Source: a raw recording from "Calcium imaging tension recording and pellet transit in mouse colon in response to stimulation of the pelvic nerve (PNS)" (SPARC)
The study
The authors stimulate the pelvic nerve of colons excised from adult mice and use calcium imaging, tension recording and pellet transit to study its effects on colonic motility. The flushed colon is kept in a dish perfused with oxygenated Krebs-Ringer solution at 35 degrees.

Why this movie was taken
It is one of many recordings of the middle colon, made in mice with GCaMP in interstitial cells of Cajal (ICC), cholinergic neurons or nitrergic neurons. Here GCaMP6f is in Kit-positive ICC (grey, brighter when calcium rises). Single widefield view, gamma 0.8, one contrast for the whole movie. There are 479 frames, each the mean of 5 raw frames, so about 0.25 s apart over about 120 s if 0.05 in the file name means seconds per raw frame. Averaging can blur fast events or motion. The pelvic nerve is stimulated at 20 Hz for 10 s; the onset is not clearly given. Scale is uncertain. Movement and bleaching are not corrected, so tissue shifts or focus changes can alter brightness. The recording was not chosen for its content and may be uneventful.

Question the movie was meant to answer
Do calcium signals in Kit-positive ICC, or the position of the tissue, change during the recording with pelvic nerve stimulation, and if so when and where?

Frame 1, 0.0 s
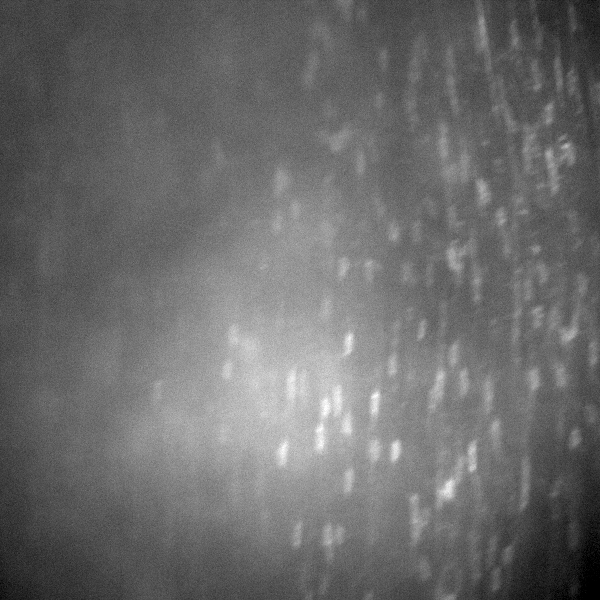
The imaged tissue is the wall of an intact mouse colon, where interstitial cells of Cajal (ICC) sit among smooth muscle cells and enteric nerve endings. In other work, ICC release calcium from the endoplasmic reticulum, which opens Ano1 chloride channels. The resulting depolarisation spreads through gap junctions to smooth muscle and makes contraction more likely. Cholinergic and tachykinin input generally raises ICC calcium, while nitric oxide suppresses it. The pelvic nerve supplies parasympathetic drive, largely through myenteric neurons, so stimulating it tests whether an extrinsic command reaches the ICC by this relay, as excitation, inhibition or a sequence of both.

Many Kit-positive cells here are spindle-shaped and parallel, some with thin processes along the same axis. They could be intramuscular ICC following a muscle layer, or ICC of a submuscular or myenteric pacemaker network drawn out along that layer. Shape and alignment in one frame cannot decide, whereas behaviour can: in the mouse colon intramuscular ICC fire irregularly (PMC6416298), while submuscular ICC fire rhythmically in waves (PMC7806270). Individual cells resolve on only one side. The curved wall may leave the focal plane elsewhere, or ICC there may be quiet.

Cells differ in GCaMP6f brightness, but a single frame cannot separate higher calcium from stronger expression, depth or focus. This is a starting reference, with no firing or contraction yet demonstrated.

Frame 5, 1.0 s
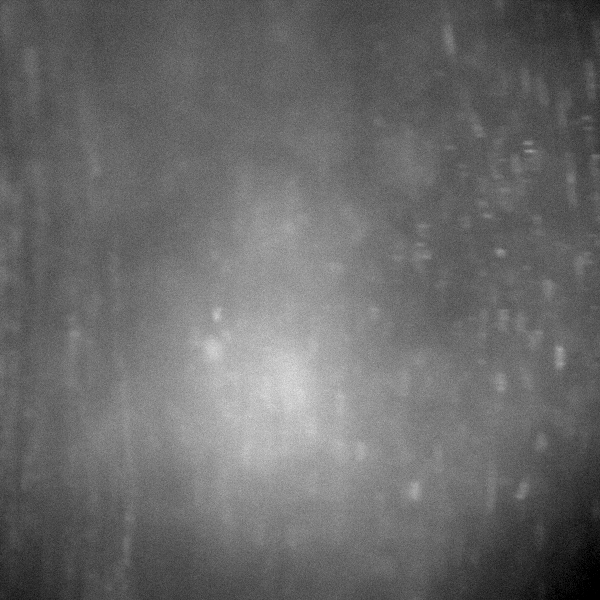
The ICC that were lit at the start are going quiet, probably as a calcium wave leaves this stretch of wall. They fade over the second, first in the middle of the tissue and later toward the far edge, where several cells remain distinct. Small puncta among them stay sharp as they fade, so loss of focus is unlikely to be the whole explanation. Meanwhile faint long strands parallel to the ICC emerge on the opposite side, either other ICC beginning to fire or strands entering focus. A single second cannot show which.

The wall is moving too. All the recognisable cells slide together across their long axis, toward the previously blurred side, by about five soma widths in the second and at a steady pace, which fits muscle relaxing, contracting or being pulled from beyond the field. One small cell brightens near the diffuse central glow at the end, either firing or entering focus. Whether the movement or the calcium change is spontaneous or nerve-driven is unknown.

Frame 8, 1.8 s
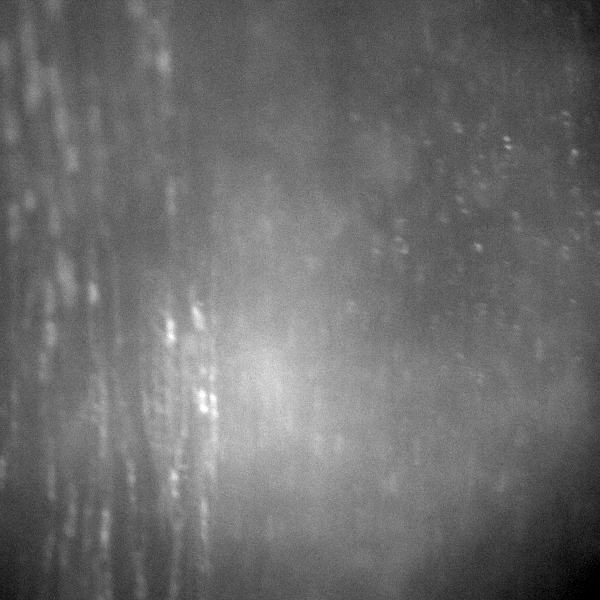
A group of ICC switches on over about three-quarters of a second, most likely a calcium wave recruiting neighbours across their long axis. The faint strands on the previously blurred side brighten first, then rows nearer the tissue centre, until the innermost cells are brightest behind an abrupt edge running parallel to the cells. The small cell that lit early is part of this group and stays bright, so recruitment is not perfectly sequential.

Focus change is a weak explanation. Even blurred cells brighten, and on the opposite side spindle-shaped ICC keep fading while small puncta among them stay sharp. Falling calcium is therefore the likelier cause of the fading there, as a previous wave leaves that region.

The tissue still drifts toward the active side, so muscle movement accompanies the signals. Gap-junction coupling probably spreads the activity, but nothing yet ties it to nerve stimulation rather than spontaneous pacing.

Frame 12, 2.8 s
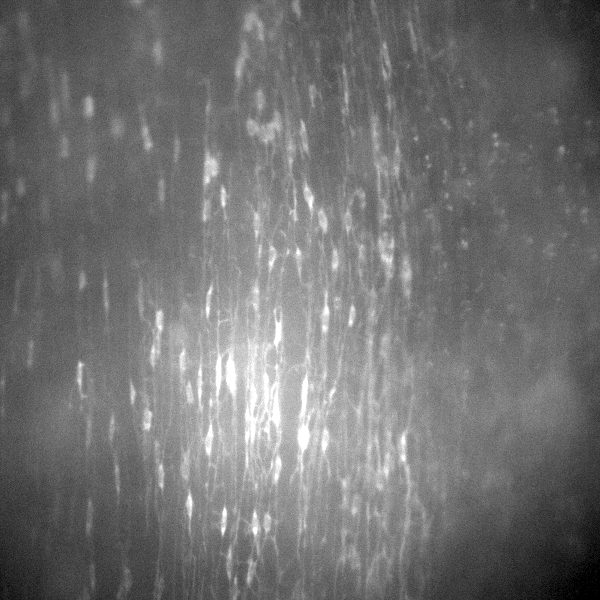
The ICC network is carrying a calcium wave, and the abrupt edge noted earlier was its front. Row after row switches on across the cells' long axis, fastest between about 2.0 and 2.5 s, until the front nears the patch of sharp puncta, which stay dim. Fine processes brighten at the front, and several cell bodies reach full brightness after the processes around them, so calcium release probably starts or rises fastest there. The lit mesh includes cross-links and branches, a plausible route for gap-junction coupling.

Behind the front, some cells bright at 1.8 s have already dimmed, consistent with calcium being pumped back into stores. The wall drifts slightly against the wave, but too little to explain this recruitment.

The first-second fading ran in the same direction, as expected of an earlier wave leaving. A network that lights in one ordered sweep behaves more like a pacemaker network than like intramuscular ICC, whose transients are irregular in other work (PMC6416298). Repeated waves suggest ongoing pacing, though nerve drive remains possible.

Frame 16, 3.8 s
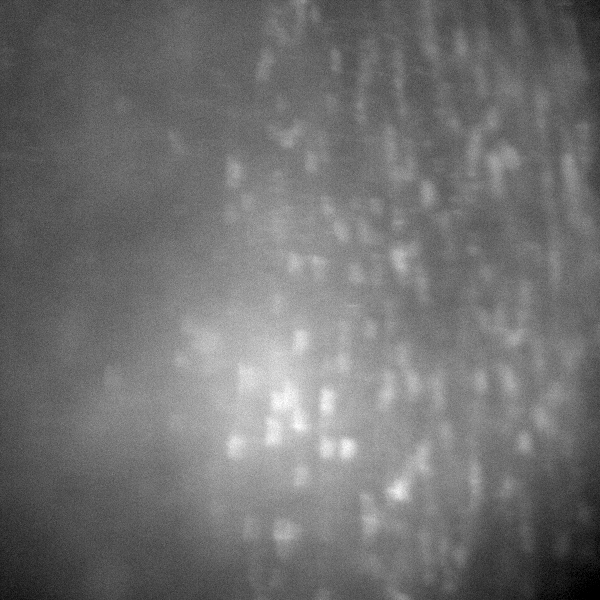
The calcium wave finishes crossing the visible network, and the muscle wall now moves with it. Beyond the old front, ICC rows near the puncta brighten by 3.0–3.3 s and those at the far edge by about 3.5 s, even as everything loses focus, so this signal is a genuine calcium rise. Some cell bodies just behind the front also brighten until about 3.3 s.

The tissue's drift reverses and speeds up. Cells shift along the wave's direction, and somewhat more on the trailing side, which may mean slight shortening across their long axis. Swollen, blunt outlines show the wall also leaving the focal plane, probably because ICC depolarisation has triggered smooth muscle contraction, although movement imposed by neighbouring colon would look similar.

On the trailing side, cells almost vanish. Calcium recovery probably contributes, but blur prevents measuring it. Processes disappearing before somata likewise need not mean they recover first. Spontaneous pacing and nerve drive remain indistinguishable.

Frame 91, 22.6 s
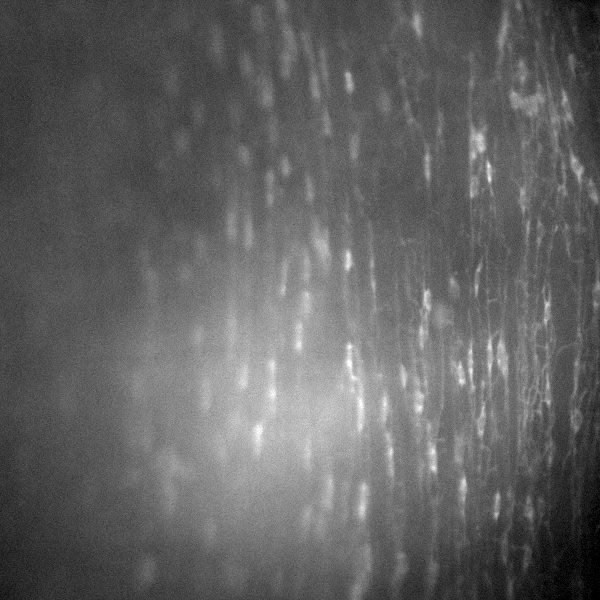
The ICC network is pacing steadily: calcium waves start at about 5, 9, 13, 17 and 21 s, all in the same direction, and the measurable ones take close to 2 s to cross the tissue. Such regularity favours intrinsic pacing over nerve modulation. The rate, about 15 per minute, matches submuscular pacemaker ICC in mouse colon (PMC7806270).

Between waves the wall also jolts back and forth from about 14.5 s. At 18.8 s spindle-shaped ICC are bright. By 19.3–19.8 s their outlines smear across their long axis as the wall moves quickly, probably because contraction follows ICC depolarisation, although jolts this abrupt could also come from neighbouring colon.

By 20.3 s some ICC are sharp again but dim, good evidence that their calcium has fallen and not only that focus was lost. A new group lights on the usual trailing side by 21.6 s, again behind a straight edge parallel to the cells. By 22.6 s somata and branched processes well beyond that edge are lit.

An isolated cell sharpens ahead of this front while the ICC are indistinct, so it probably lies at another depth. The small early-lit cell I assigned to the first wave may be the same one, entering focus and not firing.

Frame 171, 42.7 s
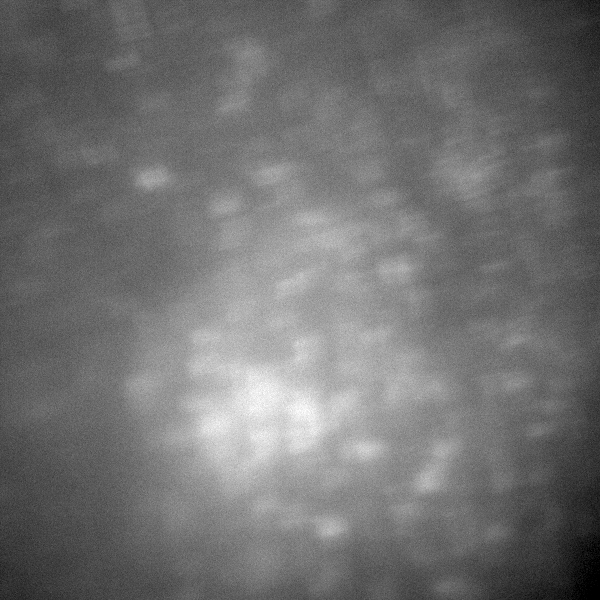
The colon wall makes by far its largest movement so far, the best candidate yet for a response to the nerve. Until then the ICC keep pacing as before, with waves starting near 25 and 29 s that run the usual way and take about 2 s to cross. At about 31.5 s, while the second of these is still lit, the wall jolts across the cells' long axis by at least six soma widths within a quarter of a second. From about 33.5 to 39 s it slides along the wave direction by most of the field width, then reverses, whereas every earlier swing covered about a third of the field. A strong contraction is likely, although a pull from contracting neighbouring colon would look the same.

For most of this episode no row of spindle-shaped ICC comes into sharp focus. The tissue still brightens near 34.5, 37 and 41.5 s, so firing probably continues at less even intervals, but tissue crossing the brightly lit centre could contribute. At 42.7 s small outlines reappear, elongated across the old axis, because rapid motion blurs each averaged frame.

The stimulus onset is unmarked. In four other recordings with the same pelvic nerve protocol, including ones of enteric neurons and muscle, the wall also first exceeds its earlier speed at about 31–36 s. A stimulus near 30 s would explain this shared timing.

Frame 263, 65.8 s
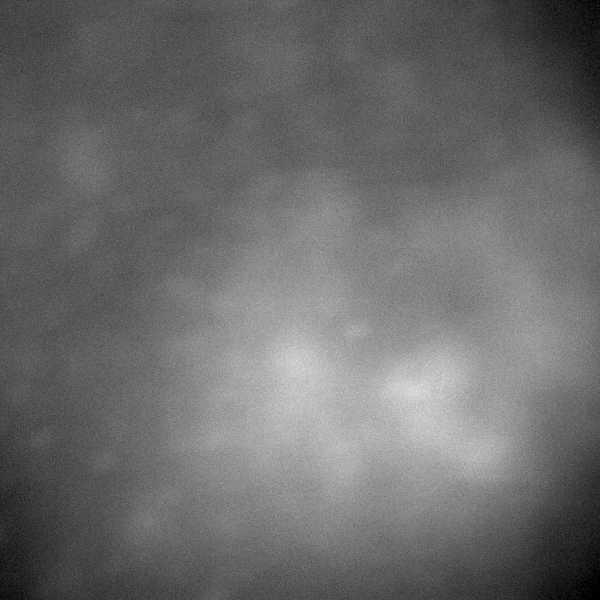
The ICC network has returned to regular firing, but its waves have changed direction and then become nearly synchronous. Near 44–45 s and again from 47.7 s, ICC on the side that used to light last fire first. At 47.9 s their rows and processes are lit behind a straight edge facing the usual starting side, and the wave crosses that way in about 1 s. From about 52 s, onset differs by half a second or less across the tissue. At 63.0 s ICC are almost invisible although puncta are sharp, then spindle-shaped cells and fine processes light nearly everywhere by 63.8 s, a genuine calcium rise. Before the large displacement, waves took about 2 s and ran the other way. A shifted pacemaker, several initiation sites or stronger coupling could explain this, and nerve drive could cause any of them.

The cells lie along their original axis, confirming that the crosswise outlines at 42.7 s were motion blur. Until about 57 s the wall creeps by half the field, bringing in a diffuse bright patch. The patch stays bright between transients, so it is probably out-of-focus tissue and not sustained ICC firing.

At 65.3 s the ICC dim as the wall leaves focus. Two compact bright cells that outlast the rest are the pair seen at 62.0 s, recognisable by their neighbours.

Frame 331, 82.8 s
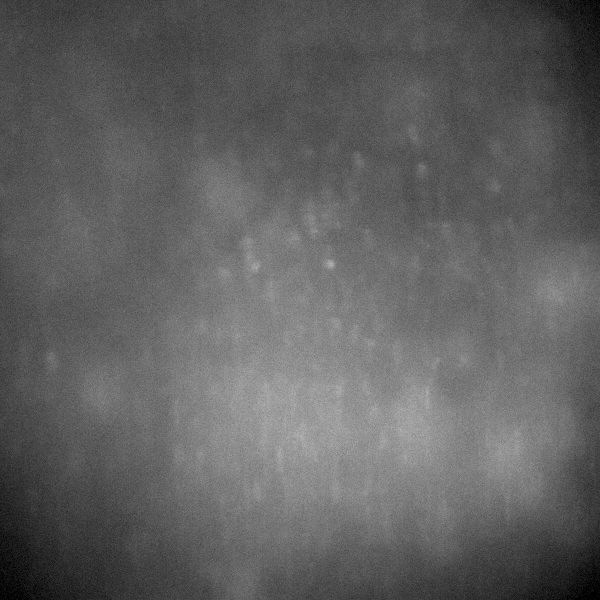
The ICC network is still generating discrete calcium transients about every 4 s, at about 67.5, 71.5, 75.5 and 79.5 s, and each recruits the tissue almost at once, over less than half a second. The side that lit last at the start of the recording now tends to lead slightly, so the fast, altered recruitment persists.

The last of these transients shows recovery unusually clearly. When motion that smears cells across their long axis subsides after 79.1 s, the ICC are already lit by 79.6 s. Somata and processes stay bright until about 80.8 s, then most fade by 81.8 s while drifting only about two soma widths. Puncta among them stay sharp, so this is a genuine calcium fall, probably from reuptake into stores and extrusion. Many processes fade into background by 81.3 s while compact somata remain distinct. Faster recovery in processes is possible, but thin structures also start with less signal.

The wall does not lurch out of focus as these ICC dim, although it swung by over a third of the field between about 74 and 78 s and then back, so the motion at 79.1 s is the return, probably relaxation. Contraction of this size therefore does not follow every transient. The ICC are neither lastingly silenced nor persistently activated.

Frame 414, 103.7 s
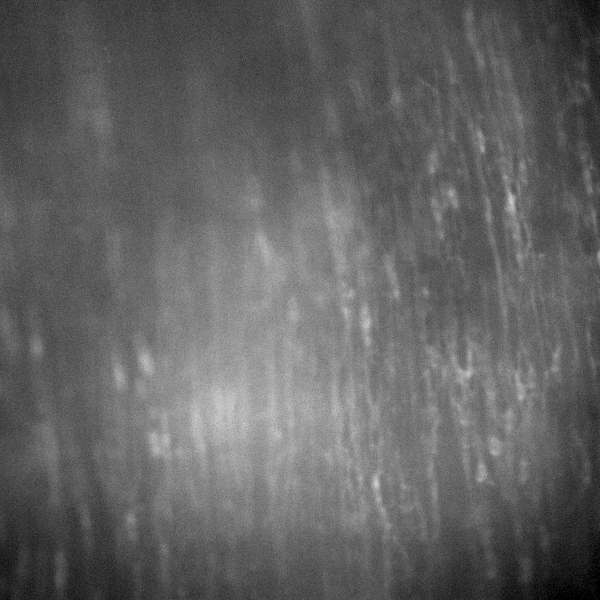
The ICC network keeps cycling past 100 s, while the way each cycle recruits the tissue begins to change back. Near 83.5, 91.5 and 95.5 s the ICC light within about half a second, led by the side that lit last at the start. Near 98.5–99.7 s cells on the original starting side light first, behind a straight edge, and the rest follow over about a second. The wall swings widely at 84–88 and 95–99 s, which complicates comparison because different tissue fills the view.

From 99.9 to 101.4 s the wall slides across the cells' long axis, slowing as it returns to focus, probably as muscle relaxes after a contraction. The ICC sharpen yet dim by 101.9–102.2 s; because better focus should make them stand out more, their calcium is really falling. This again fits a contraction outlasting the transient, though neighbouring colon could be pulling.

After about a second of quiet, ICC near the original starting side light at 102.9–103.2 s, then a separate group on the far side by 103.4 s. By 103.7 s long rows and branched processes are lit across much of the tissue while recognisable cells barely shift. Two initiation sites whose waves converge would explain this pattern. The nerve's contribution remains unresolved.

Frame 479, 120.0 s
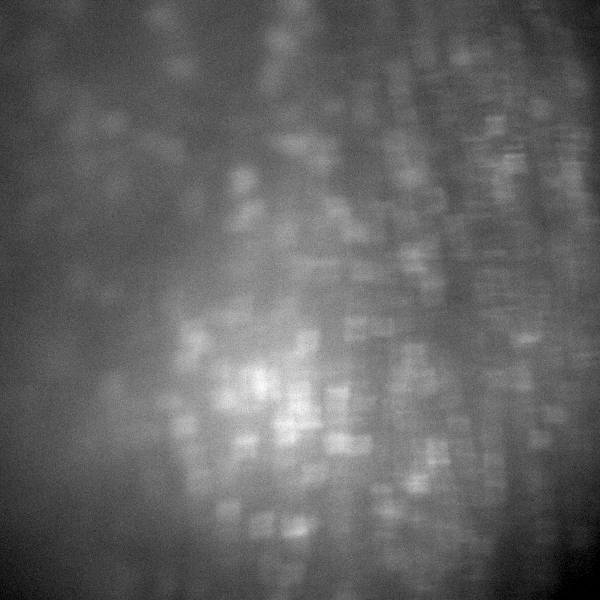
The ICC network ends the recording still pacing at about 4 s per cycle, and its waves again start on the original side. Near 107 s, ICC on that side light first and the rest follow within about half a second. The wave of 114–116 s takes nearly 2 s to cross, as slowly as the first ones. The reversal and near-synchrony were therefore temporary. That would suit a passing influence, but the imaged tissue has also drifted back toward its starting place.

Somata and fine processes are lit at 116.2 s. Processes fade first, though they start fainter, and most somata are gone by 118.0 s. Puncta stay sharp throughout, so calcium really falls, probably through reuptake and extrusion.

After a brief quiet, ICC on the original starting side light from about 118.3 s, reach a straight edge by 119.0 s, then central and far rows follow by 120.0 s. Motion starts before the wave finishes: the wall reverses its slow drift and moves along the wave, smearing cells across their long axis. Contraction following ICC depolarisation is likely, and in other work displacement lags submuscular ICC calcium by about 0.2 s (PMC7806270), but a pull from neighbouring colon remains possible. No lasting silencing or activation is left at the end.

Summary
ICC in the mouse colon wall fire together in calcium waves about every 4 s throughout the recording. In other work, ICC calcium opens Ano1 channels, and the depolarisation passes through gap junctions to muscle. In this movie, until about 31 s each wave lights row after row across the cells' long axis, always in the same direction, usually taking about 2 s to cross.

At about 31.5 s the wall jolts, and from 33.5 to 44 s it slides by most of the field and back, far more than before. ICC are then mostly out of focus, although brightening continues at uneven intervals. When they resolve again, the waves first run the opposite way (44–49 s, about 1 s to cross) and then recruit the tissue almost at once (about 52–96 s). From about 99 s, and clearly at 114–120 s, the original direction returns, with slow crossing near 115 s.

ICC calcium really falls between waves: near 82 s and 118 s, cells fade while puncta stay sharp. The wall often slides as or after a wave crosses, probably through contraction, although neighbouring colon could be pulling it.

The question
Probably yes, but not proven. Calcium and tissue position both cycle from the start, so pacing itself does not need the nerve. The best candidate for a nerve effect is the large displacement at about 31.5–44 s, with the changed wave direction and speed that follow. In four other recordings with the same protocol, of ICC, of cholinergic neurons with muscle and of nitrergic neurons, the wall also first exceeds its earlier speed at about 31–36 s, which suggests a shared stimulus near 30 s. One of those colons already moved a lot beforehand, and the stimulus is not marked in any.

The brightening in the kymograph at about 54–67 s is probably not sustained ICC activity. It comes from a diffuse patch that stays bright between transients, appears when the wall is most displaced and leaves when the wall moves back. No lasting silencing or activation follows. Stimulus timing, motion correction and nerve-blocked controls are needed.

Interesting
1. Wave direction reverses after the large displacement, recruitment becomes nearly synchronous, and the original pattern returns about a minute later. A shifted pacemaker, extra initiation sites or faster conduction could do this, with nerve input or stretch as the trigger. I am confident of the change and unsure of its cause, because the imaged tissue also shifts. Wider, motion-corrected imaging with tetrodotoxin or nerve section would test it.

2. Fine processes light before several somata at the front (2.0–2.8 s) and fade before them (81.3, 116–118 s). Release may start in processes, with faster recovery there. I am fairly confident of the order of onset, but weakly of recovery, because thin structures start dimmer. Confocal imaging of single cells, normalised to a calcium-insensitive marker, would test both.

3. The rhythm of about 15 per minute and its spread as waves match submuscular pacemaker ICC in mouse colon (PMC7806270), whereas intramuscular ICC there fire irregularly (PMC6416298). These cells therefore probably belong to a pacemaker network despite their spindle shape, although submuscular ICC are described as stellate and myenteric ICC remain possible. I am confident of the rhythm and unsure of the layer. Layer-resolved imaging would settle it.

